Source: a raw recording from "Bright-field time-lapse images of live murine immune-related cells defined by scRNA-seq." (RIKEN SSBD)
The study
The depositors filmed single live mouse cells, then isolated each with an automated cell picker and profiled it by single-cell RNA sequencing, which gave its type. One set covers three cell lines (T cell, leukemia, hematopoietic progenitor); another covers primary blood CD4+ T, CD8+ T and B cells.

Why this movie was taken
It is one of many recordings in a collection pairing live-cell images with sequencing-defined types, and was not chosen for a particular event. The target cell was assigned to the T cell line; the three lines were imaged as a mixture (inferred from the file name). Any other cell in view is of unknown type. No treatment or control is recorded; medium, temperature and substrate are unknown. Greyscale bright field, Nikon Ti2-E, 20x objective, one focal plane; brightness is optical contrast and depends on focus, not a reporter. 30 frames, 1 min apart, 0 to 29 min, none dropped or averaged. The 32 x 32 µm crop, enlarged 4x to 0.08 µm per pixel, appears re-centred on the cell in each frame (inferred), so travel across the dish cannot be read.

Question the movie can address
What do the cell's outline, size, internal texture and any contacts with neighbours look like over 29 min, and do they change?

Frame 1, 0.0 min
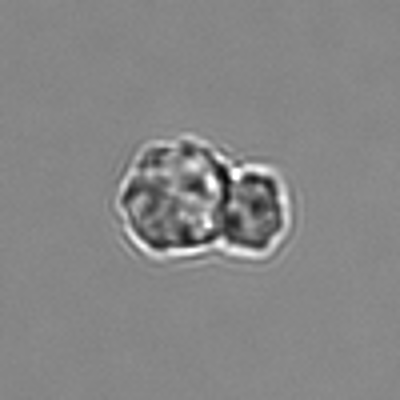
The system is a live mouse lymphoid cell, assigned by sequencing to a T cell line, whose profile is split by a deep waist into a larger and a smaller body. Such cells are mostly nucleus inside a thin layer of cytoplasm, bounded by a membrane over a contractile actin–myosin cortex. Cortical tension rounds the cell, while local actin growth or weakening of the cortex pushes out ruffles, lobes or blebs. When cells touch, adhesion molecules such as integrins can flatten and widen the contact against that tension. The recording asks whether outline, texture and waist hold or remodel over 29 min.

At the start, the larger body, about 8–9 µm across, keeps a sharp, slightly angular edge, which suggests an intact cortex that is not perfectly relaxed. Its coarse mottling probably combines nucleus, organelles and vesicles, which bright field cannot separate. The smaller body, roughly 5 by 7 µm, has its own rim and internal structure, and meets the larger one along a broad, dark boundary with a notch at each end.

The outline looks like two adherent cells, but its size argues for caution. Both bodies together cover only about 84 µm², whereas isolated cells of this T cell line in three other recordings of the set cover about 140–215 µm², and one leukemia cell about 80 µm². One small cell with a large lobe therefore fits at least as well as two unusually small cells, and an unequal late division is not excluded. The crop centres on the pair, so it does not show which body was the target.

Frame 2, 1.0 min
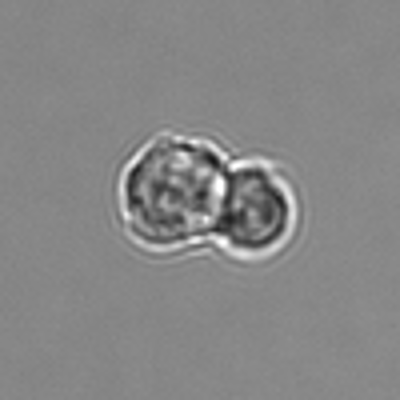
Both bodies reshape their free surfaces within a minute while staying joined, so the outer cortex is changing faster than the contact. The smaller body loses its boxy corners and bulges into a smooth arc on the side away from its partner. The larger one rounds out along its lower outer flank but keeps a blunt corner on its upper edge. Actin turnover and myosin tension, which remodel the lymphocyte cortex over seconds to minutes, probably drive this. A slight roll or focus change could contribute, and would also alter the internal mottling, so its rearrangement cannot be read as organelle transport.

The junction stays about 6 µm long, and the bright patch beside it in the larger body remains in place, which argues against a large rotation. The lower notch looks a little deeper, as expected when both surfaces round up beside a held contact. One interval cannot show whether the cells are separating, and a late division remains possible.

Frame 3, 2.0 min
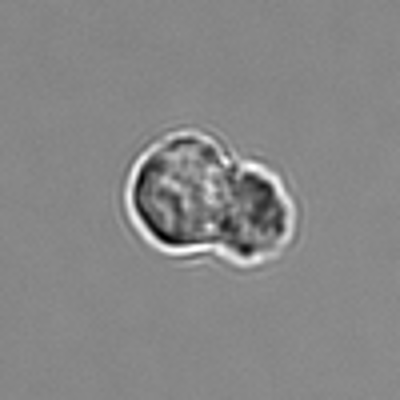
The two bodies swap surface states while staying joined. The larger one loses its blunt upper corner and becomes smoothly rounded, as expected if cortical tension pulls in a local protrusion. The smaller one gives up its smooth arc for a faceted, slightly scalloped outer edge, probably from uneven actin growth or small blebs. Shape changes are therefore reversible over about a minute and differ between the two ends.

The dark boundary between them is no longer continuous, and mottled texture now runs across the waist, although both notches persist. One cell whose contents extend into a large lobe could explain this; so could a tilted or overlapping contact, no longer seen edge-on. Membrane fusion is not shown. The small bright and dark spots near the lower notch keep their places, which argues against a large roll, but the larger bright patch breaks up and was a poor landmark. The open waist, together with the small total size, favours a single lobed cell slightly, without settling the count.

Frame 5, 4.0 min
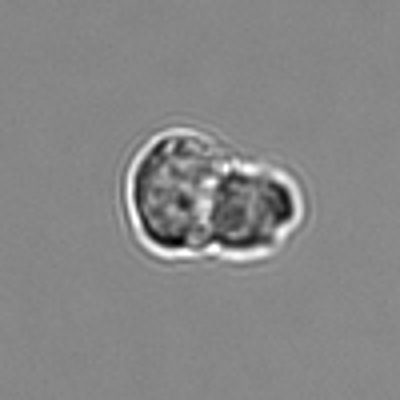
The waist closes visibly again, as a distinct boundary returns between the two bodies after its brief loss. At 3 min the larger body's rounded face bulges toward its partner; by 4 min the boundary is nearly straight, still about 6–7 µm long. Flattening could reflect a shifting balance of cortical tension and adhesion between two cells, a constriction tightening within one, or simply a tilting waist. A line that comes and goes within minutes does not count cells: in another recording of the set, a progenitor carrying a bud about 4 µm wide shows a dark line across the bud's neck that also appears and vanishes between frames.

The smaller body changes shape most. It first narrows to a blunt point with a dented lower flank, then fills out that flank and forms a rounded lobe beside a new notch at its free end. Local protrusion and contraction probably drive this. The larger body loses a brief upper bump and extends a thin, faint edge into the upper notch, possibly a ruffle. A ring about 1.5–2 µm wide beside the lower junction may be a vesicle or a membrane fold; one frame cannot tell.

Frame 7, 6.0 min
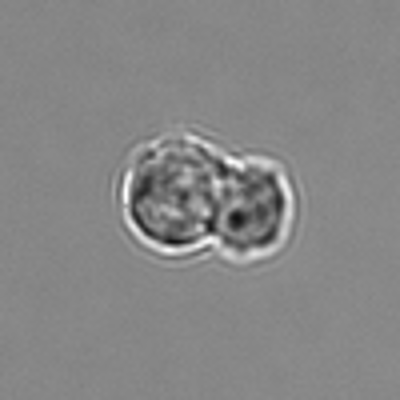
The joined bodies keep remodelling their free cortex while the contact holds at roughly 6 µm, so neither separation nor further constriction is evident. The smaller body absorbs its end lobe and the notch beside it by 5 min, then shortens by about 1 µm along the pair's axis and becomes blunter and broader at 6 min. Retraction of a protrusion by cortical tension would fit, although tilt could also foreshorten it.

The larger body shifts its irregular margin: a pale cap swells beside the upper notch at 5 min, and by 6 min its crown has a thin, ragged edge while the lower flank stays smooth. This suggests successive ruffles or shallow blebs on the upper side, but part of that edge may have left focus.

The ring beside the lower junction is gone by 5 min, favouring a transient fold or a vesicle leaving focus. A dark spot about 1 µm wide in the smaller body at 6 min could be a granule or vesicle; one frame cannot identify it.

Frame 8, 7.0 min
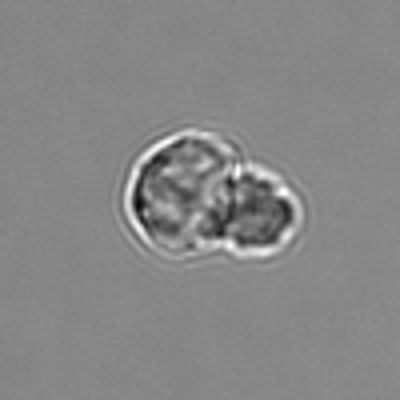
The larger body swaps which side of its cortex is irregular while the waist holds. Its ragged crown becomes a continuous, gently arched rim, and its previously smooth lower flank turns pale and thin-edged, bulging slightly toward the lower notch. Local recovery of cortical tension above, with a shallow bleb or ruffle below, would explain this. A slight roll or tilt could do the same by changing which margin is in focus, so my earlier idea of ruffling confined to the upper side is weakened.

The smaller body narrows by about 1 µm across and tapers at its free end, reversing its broad, blunt shape at 6 min. Its dark spot is gone, so it was transient or left focus.

The boundary between them is dark and nearly straight again, about 5 µm long, which fits either two apposed cells or a tightened constriction in one. A pale arc now curves through the larger body beside it, perhaps a nuclear edge, a fold or overlap of the two bodies. Neither separation nor progressive constriction is evident.

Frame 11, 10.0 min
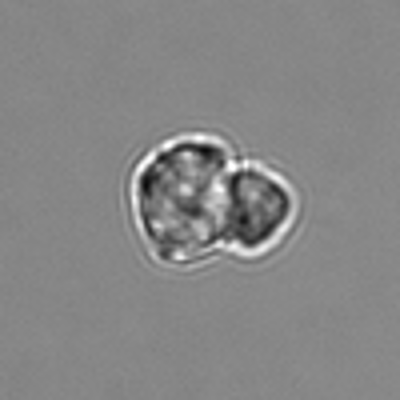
The smaller body now shows a nearly closed dark margin that bows toward its partner at 10 min, so the waist is as sharply drawn as at any earlier time. Two apposed cells would give this picture, and so would a tight constriction between the body and a lobe of one cell; the rim alone cannot decide, and a late division is still possible. The combined area stays at about 80–85 µm², still little more than half that of one typical cell of this T cell line in other recordings, which keeps the single-cell reading alive. The boundary again spans about 6 µm while the cortex on each side remodels.

The smaller body changes fastest. By 8 min it tapers to a narrow wedge, the lower notch almost flattens and a dark band crosses its interior, outward of the upper notch. The bodies may overlap or tilt there, so this band need not mark the contact. It broadens by 9 min, then becomes a compact, blunt triangle as the lower notch returns, consistent with a protrusion retracting under cortical tension.

The larger body is nearly round at 8 min, gains a blunt upper peak at 9 min, then smooths it as a lower corner pushes out by 10 min, probably a small bleb or ruffle. Its irregularity therefore keeps moving around the cortex, with no stable front evident.

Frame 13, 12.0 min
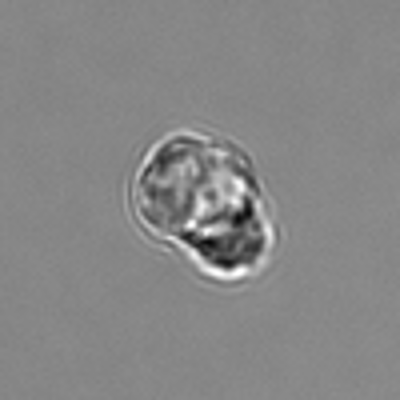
The joined bodies reorient abruptly and begin to tilt. The smaller body still lies beside the larger at 11 min but has swung roughly 45° around it, toward its lower side, by 12 min. A loosely anchored two-lobed object turning as a unit explains this simply; the smaller body crawling over its partner is not excluded. The pale patch beside the waist stays beside it, slightly favouring turning together, but it has been an unreliable landmark and the larger body's other texture is unrecognisable.

Before the swing, the larger body rounds up, absorbs its lower corner and bows into its partner along a continuous dark margin about 6 µm long. The boundary curved the other way at 10 min, so its curvature reverses within a minute, perhaps as relative cortical tension shifts or the pair tilts.

At 12 min, the notches are shallower and two dark bands flank a pale strip at the waist. The larger body's outer rim loses much of its halo while the smaller body's stays strong, and the projected area falls by about a tenth. The two ends have therefore probably moved to different heights, so partial overlap after tilting explains the blurred waist better than fusion, which is not shown.

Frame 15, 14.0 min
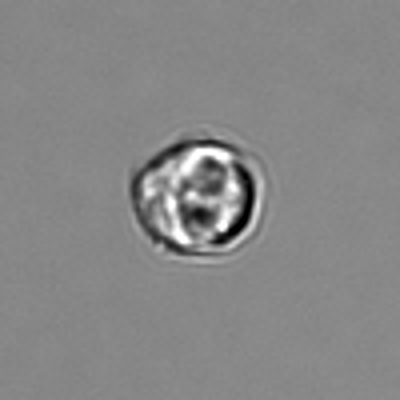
The two-lobed body tips out of the image plane and loses its outline within two minutes, most abruptly between 13 and 14 min. At 13 min, the smaller body first rounds into a smooth, broad lobe without a continuous boundary against its partner. The larger body's rim becomes finely scalloped and loses its bright halo, which the smaller body keeps, so the two ends already lie at different heights. By 14 min, a single rounded profile about 10 by 9 µm replaces one roughly 11–12 µm long, and no second body remains alongside.

Projected area falls from about 82 µm² at 11 min to 61 µm², which lobe withdrawal into one rounded body would not by itself require but stacking along the optical axis would produce. A pale-edged oval inside the outline, about 5 by 7 µm, could be the nearer lobe or cell seen end-on, or a nucleus, and the two dark patches within it cannot be identified. The rim is halo-free on the side where the larger body lay and haloed on the other, continuing the contrast seen at 13 min.

Tipping fits one lobed cell as well as a doublet, so it does not count cells. Withdrawal of a protrusion, detachment, or the crop switching to another cell is less likely but possible. Neither engulfment nor fusion is shown, and internal texture cannot be compared directly across the focal change.

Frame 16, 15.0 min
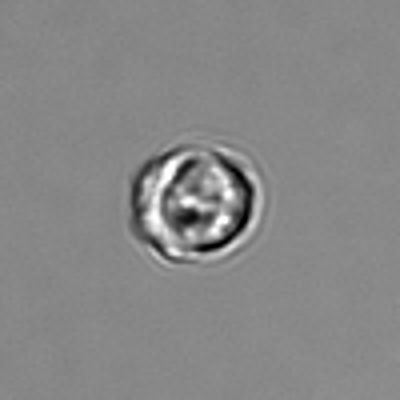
The compact profile persists instead of reopening into two lobes, so the collapse by 14 min was not a momentary flicker. The outline stays near 9–10 µm across. The dark lower patch and the bright spot above it remain recognisable, so this is probably the same object at a similar orientation; the upper dark patch fades.

Inside, the pale-edged oval gains a dark arc on one flank that nearly joins the opposite outer rim, enclosing a round body about 7–8 µm wide beside a crescent roughly 2 µm wide. One lobe or cell lying partly over another would produce this, and the projected area, now at its smallest at about 58 µm², also favours stacking. An eccentric nucleus with cytoplasm beside it could look similar, and focus may have sharpened that edge.

The crescent still lies on the halo-free side, where the larger body lay at 13 min, so the crescent may be the edge of that body and the enclosed disc the former smaller one. The link is tentative, because the disc is wider than the smaller body was. The crescent's margin changes most, forming a shallow, faint bulge above a dent, perhaps a small bleb or ruffle. Neither engulfment nor fusion is shown.

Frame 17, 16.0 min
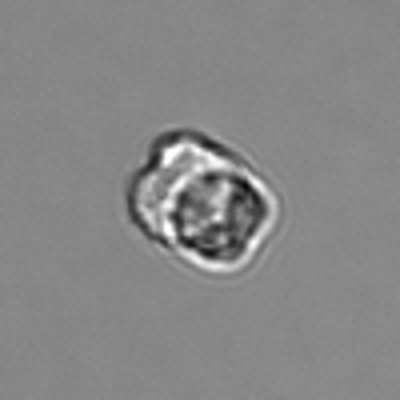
The compact profile opens again within a minute, as the thin crescent on its flank widens from about 2 µm to 3–4 µm and forms two rounded lobes with a notch between them. The enclosed body stays roughly 7 µm across but becomes angular, so most of the new length, about 12 µm overall, lies in this cap. The projected area recovers from about 58 to 74 µm², as expected if a stacked part tips back into view. Extension of a broad, blunt protrusion by local actin growth or blebbing could contribute; the cap's pale, sparsely textured interior fits that reading.

The cap has a dark rim around a bright interior, while the body has a bright rim around a darker one, so they probably lie at different heights. The same contrast divided the two ends at 13 min, with the larger body on the cap's side and the smaller on the body's. The cap may therefore be the former larger body coming back out, rather than the smaller one, but no internal landmark proves it: the enclosed body's former dark patch and bright spot are no longer recognisable. From here the two parts cannot be matched securely to those at the start. The collapse at 14 min was at least partly reversible, which weakens lasting detachment as an explanation.

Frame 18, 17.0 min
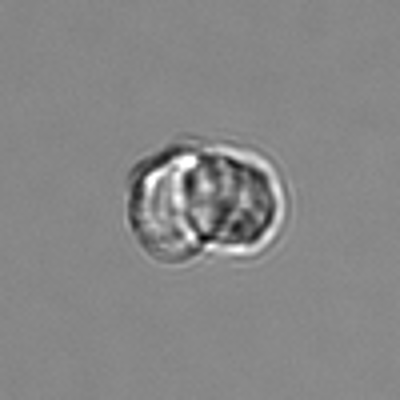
The object now shows two rounded, partly overlapping bodies. The cap loses its two-lobed edge and the notch between the lobes, and becomes a smooth, domed body about 9 µm tall. A fresh cleft separates it from its partner on the lower side, while the upper junction is only slightly indented. Overall length stays near 12 µm, so the cap rounds up and the object turns by perhaps 30–45° rather than its parts moving apart.

A dark arc runs from the cleft into the darker body, with the near boundary enclosing a lens-shaped zone about 3 µm wide. If this arc is the cap's hidden edge, the cap is about 8 µm wide, similar to its partner. That makes it too large for a thin ruffle or small bleb, although nuclear or organelle texture could mimic the arc. A closed hidden edge would favour two cells; a bulky lobe folded beside the body of one cell would also overlap it.

The two rims keep opposite contrast, consistent with different heights. Cortical tension probably rounded the cap, but turning could contribute. Detachment is not evident, and a late division remains possible.

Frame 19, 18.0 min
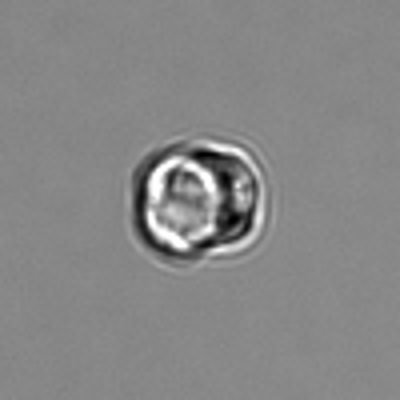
The two bodies tip further over one another, shortening the object from about 12 µm to 10.5 µm, reducing its projected area slightly and making the lower cleft shallower. The former cap now shows a nearly closed bright rim, about 6 by 7.5 µm, inside a dark outer edge, while its partner remains exposed as a crescent 3–4 µm wide. A nearly complete rim is the strongest sign so far of two overlapping bodies, although an eccentric nucleus or focus-dependent refraction could also produce a ring, and two bodies need not be two cells.

The prominent internal boundary now bows toward the partner, whereas at 17 min it bowed toward the cap. Probably the cap's edge has become the more visible one as tilt or focal height changed; a pressure-driven reversal of the contact is less likely at this speed.

The compact state of 14–15 min has thus recurred after opening at 16–17 min. This favours a loosely anchored, two-lobed object that rocks, whether its lobes belong to a doublet held by adhesion or to a single cell. Active crawling or cortical contraction could contribute. Neither engulfment nor fusion is shown.

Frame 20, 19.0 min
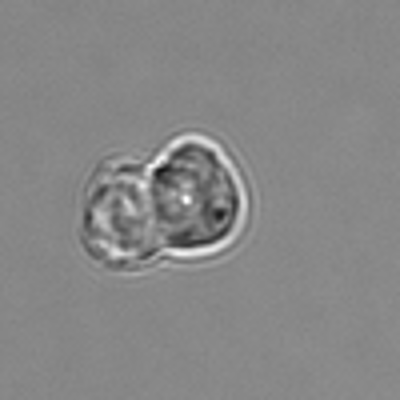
The two bodies swing back out from their overlap within a minute, yet stay joined. The object lengthens from about 10.5 to 12.5–13 µm, close to its starting length, and its area returns from about 70 to 84 µm², the value at the start. Notches reopen at both ends of a waist about 7 µm long. The partner exposed only as a crescent at 18 min is now a textured body about 8 by 10 µm. Uncovering a hidden body explains this more simply than such rapid growth, supporting rocking and arguing against engulfment; it applies equally to a lobe of one cell, to a doublet and to an incompletely separated dividing pair.

The smaller body's heavy paired rim becomes thin and faint, so it probably lies nearer the focal plane after tipping down. Much of the texture change is therefore optical. The crop is now centred on the larger body rather than on the whole, so the depositors' tracking probably treated that body as the target.

The larger body tapers to a blunt upper crown, while the smaller carries a thin, pale flap above its upper flank, perhaps local protrusions or shallow blebs. The larger body's bright central spot and dark peripheral spot could be vesicles or granules.

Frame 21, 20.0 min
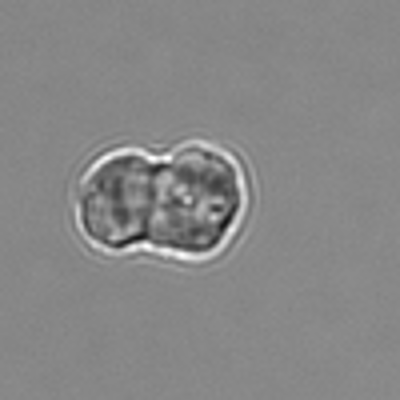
The two bodies settle side by side at similar heights, completing the swing out of overlap while staying joined. The smaller one now has the same bright-edged rim as its partner, so at 19 min it was probably still at a different height, and my inference that it had reached the focal plane was premature. Length stays near 13 µm, and a dark boundary about 6 µm long again spans the waist between two notches. Two apposed cells and one deeply constricted cell both fit, with no sign of separation or further constriction. The lobes are now nearer in size than at the start, so either their sizes have changed or the view has.

The larger body's central bright spot and peripheral dark spot keep their places, although the dark spot flattens and gains bright flanks. The larger body therefore probably rolled little, and the smaller one did most of the tilting.

The larger body absorbs its tapered crown, leaving a shallow pale dome there and a straighter lower outer flank; cortical contraction beside a small bleb or ruffle would fit. The smaller body's pale flap is gone, but levelling could have removed it from view.

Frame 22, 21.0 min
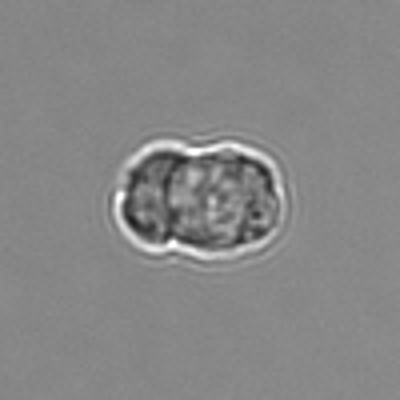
The waist shifts along the object toward the smaller body while total length and area hold, at about 13 µm and 86–89 µm². The larger body goes from roughly 7.5 to 9.5 µm along the axis, while the visible part of the smaller one shrinks from about 6 to 4 µm. The boundary, nearly straight at 20 min, now bows into the smaller body. Two cells sliding over each other should shorten the pair, unless the upper one spread at the same time. A constriction travelling along one cell, with contents passing from the small lobe into the large one, keeps the length constant more simply. Contractile actin waves that squeeze a suspended cell and later retract its bulges are known in fly fat body cells [PMC12148041]; whether these lymphoid cells use them is a guess. The lower notch sharpens and the upper one becomes shallower, without evident separation.

Within the larger body, a faint dark line now divides a mottled, rounded region about 6.5 µm wide from a narrow outer zone holding the dark spot. A nucleus beside organelle-bearing cytoplasm would fit, but a membrane fold could look the same. If the bright and dark spots are the same structures, they have moved from about 2.3 to 3.5 µm apart, consistent with elongation or a slight roll. The upper pale dome shrinks to a small pocket, as a retracting bleb might.

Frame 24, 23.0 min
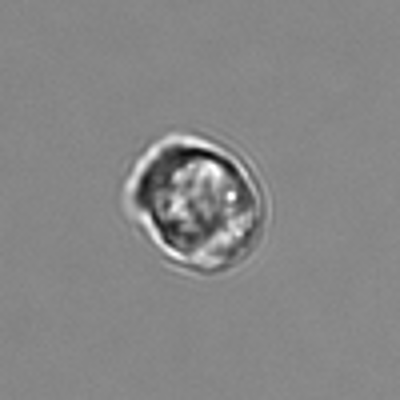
The object tips into a third compact state while still joined. At 22 min, the larger body's edge bows deeper into the smaller one, the upper notch flattens, and the larger body's far end loses the heavy rim. Most of the change follows by 23 min: the axis swings about 40–45°, length falls from about 13 to 11 µm and area from about 89 at 21 min to 69 µm². The smaller body remains as a dark crescent around a mottled body roughly 7 µm wide. The lower notch persists.

At 22 min a bright spot in the larger body's outer zone lies near the earlier dark spot. It could be the same granule or vesicle at another focal height, or the former central bright spot displaced. The lost far rim and reduced area point to that end moving out of focus, so tilt probably explains much of this step, on top of the waist shift of 21 min.

A pale, straight-edged zone about 2–3 µm wide appears opposite the crescent. It could be organelle-bearing cytoplasm beside the nucleus, or a shallow protrusion. This compact phase, after those of 14–15 and 18 min, supports a rocking two-lobed object. The shrinking small end is equally consistent with a lobe being drawn in, so the number of cells remains open.

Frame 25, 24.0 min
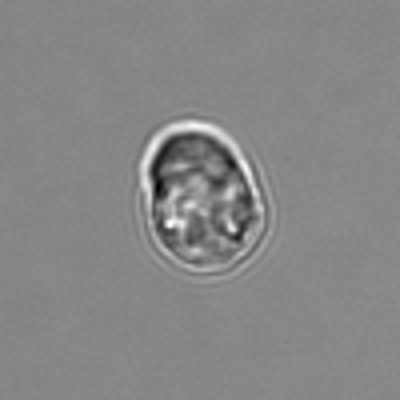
The object partly opens from its compact state but keeps a smooth shared outline, so the smaller part is either still overlapping the larger or being drawn into it. The profile becomes an egg about 12 by 10 µm, and the dark crescent of 23 min is now a domed cap 3–4 µm deep. The cap lies roughly 20–35° further round, in the same sense as the swing a minute earlier, so the object keeps turning. An uneven dark band at the base of the cap may mark a waist or an overlapped edge. The remaining notch has nearly flattened and no clear boundary spans the object, which one cell rounding up its lobe under cortical tension would explain. A doublet still tilted out of plane remains possible.

The cap's rim is heavy and the opposite rim thin, consistent with tilt. The larger body's pale, straight-edged zone has vanished, making a stable organelle-rich region less likely than a fold or tilt-dependent view. The bright spot cannot be matched securely to either new one, so rolling and organelle movement cannot be separated.

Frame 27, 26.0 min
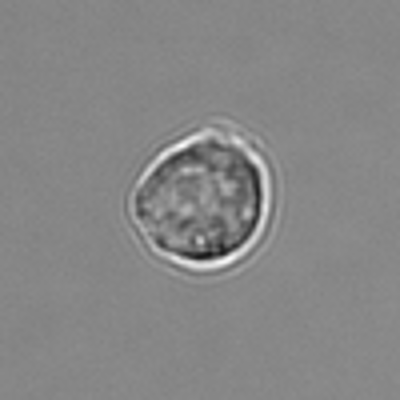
The body now looks like one cell that has drawn in its lobe. By 25 min the last notch and the dark band at the cap's base disappear, leaving a pear about 12.5 by 10 µm. By 26 min this shortens and broadens to a blunt-cornered profile about 11 µm each way. Its rim is fairly even and no internal edge marks a second cell.

Stacking shrank the visible area in each compact phase, to about 58–61 µm² at 14–15 min and 69–70 µm² at 18 and 23 min. This rounded profile instead covers about 80–84 µm², close to the earlier two-lobed one, and has a haloed rim nearly all round, so it is not simply another tipped view. A single cell absorbing a large lobe by cortical contraction and widening elsewhere fits better. Two flattened, overlapping cells remain possible, and fusion is not shown.

The finer, more even mottling probably reflects a new focal height or roll as well as reshaping. At 26 min a small peak with a thin, irregular edge suggests a local ruffle or bleb. It lies close to the narrow end of the pear, the end where the cap had been.

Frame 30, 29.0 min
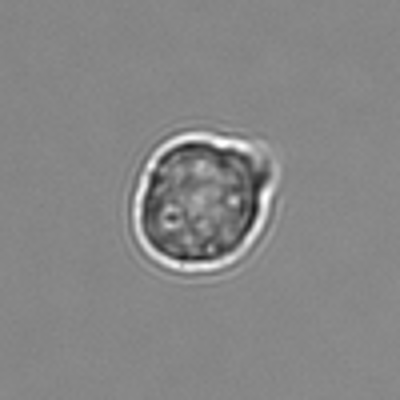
The body stays compact and concentrates its surface activity at one pole, which favours a single polarised cell with a largely rounded cortex. A shallow upper-flank dent at 27 min is smooth by 28 min. The small peak seen at 26 min is followed by a ragged corner, then a thin, pale flap that by 29 min spans about 3 µm and projects about 1 µm, with a dark fold at its base. This pole shifts some 45° around the edge from 26 to 29 min, in the same sense as the cap's turn at 23–25 min. It may thus be the end where the lobe was withdrawn, carried round as the body rolls.

T cell blebs in another study expanded in about 19 s and retracted in about 32 s [PMC7028084]. Irregularity lasting several minutes is therefore more likely a ruffle, a lobe remnant or successive blebs than one bleb. No directed front is established.

A dark spot at 28 min gains a bright ring about 1.7 µm wide by 29 min. It is probably a vesicle or granule coming into focus. It also shifts by about 1 µm in the sense of that roll, whereas a bright spot near the opposite flank moves less, so any roll in the last minute is modest.

The recording ends with no second lobe reappearing. An overlapping partner remains possible, and no fusion, engulfment or completed division is shown.

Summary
Lymphoid cells balance two forces: actin–myosin tension rounds the cell, while local actin growth or cortical weakening pushes out lobes, ruffles or blebs. Adhesion can also hold neighbours together. From 0 to 11 min, a larger and a smaller body stay joined across a waist of about 5–7 µm while their free surfaces change within single minutes. The axis swings at 11–12 min as one end leaves focus, and by 14 min the object becomes a compact profile about 10 by 9 µm. It reopens with a lobed cap at 16 min, compacts again at 18 min, and is two-lobed and about 13 µm long at 19–20 min. From 21 min the waist moves toward the smaller end, the object tips again at 23 min, and the waist is lost by 25 min. The body is rounded at 26–29 min, with a small flap at one pole.

The rocking is well supported; the number of cells is not settled. One small, loosely anchored cell that tumbles and finally draws in a large lobe fits the total size, the travelling waist and the ending. A rocking doublet of unusually small cells fits the overlapping rims at 16–18 min. Separation, fusion, engulfment and completed division are not shown.

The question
The movie answers this partly. Outline clearly changes: two-lobed at 0, 7 and 20 min, compact at 14–15, 18 and 23 min, and rounded at 29 min. Length varies between about 9.5 and 13.5 µm. Projected area is the same at 0, 20 and 29 min, about 84–86 µm², so growth is not evident; it falls to 58–70 µm² only in the compact phases, when part of the rim also loses its halo, as tilting would produce. Internal texture goes from coarse, patchy mottling at 0 min to finer, lower-contrast mottling at 26–29 min, although focus and roll prevent reading this as organelle reorganisation. Contact is unresolved: the dark waist could be a cell–cell junction or a constriction within one cell. At 29 min no second body is visible.

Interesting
1. The whole object is small. It covers about 84 µm², against medians of 152–195 µm² for isolated cells of the same T cell line in three other recordings and about 80 µm² for one leukemia cell. Two typical T-line cells would not fit. I favour one cell, with moderate confidence, since three controls cannot bound cell size. Leukemic B lymphocytes both alternate between round and irregular forms and make brief contacts with one another [PMC3995717], so behaviour alone cannot decide. Membrane and nuclear dyes with fast z-stacks would count cells.

2. At 20–21 min the waist moves about 2 µm along the object at constant length, and the lobe is then lost by 25–26 min. A constriction travelling along one cell would explain this; confidence is low to moderate. Myosin II inhibition should stop the waist moving and slow lobe withdrawal. In T cells, inhibiting myosin II or Rho-kinase attenuates formation of the uropod, the rear lobe of a migrating cell [PMC3619129].

3. Surface activity ends at one pole. It drifts round the edge from 26 to 29 min, continuing the turn of the cap, so it may mark the end where the lobe was withdrawn. This could reflect polarity or a locally weak cortex; confidence is moderate for the pattern, low for the cause. F-actin and membrane reporters would distinguish a ruffle, actin-rich from the start, from a bleb, initially actin-poor.

4. A ringed spot about 1.7 µm wide at 29 min could be a vesicle or granule, perhaps a lysosome or lipid droplet. Its identity is very uncertain. Lysosomal and lipid dyes with z-stacks would test this.

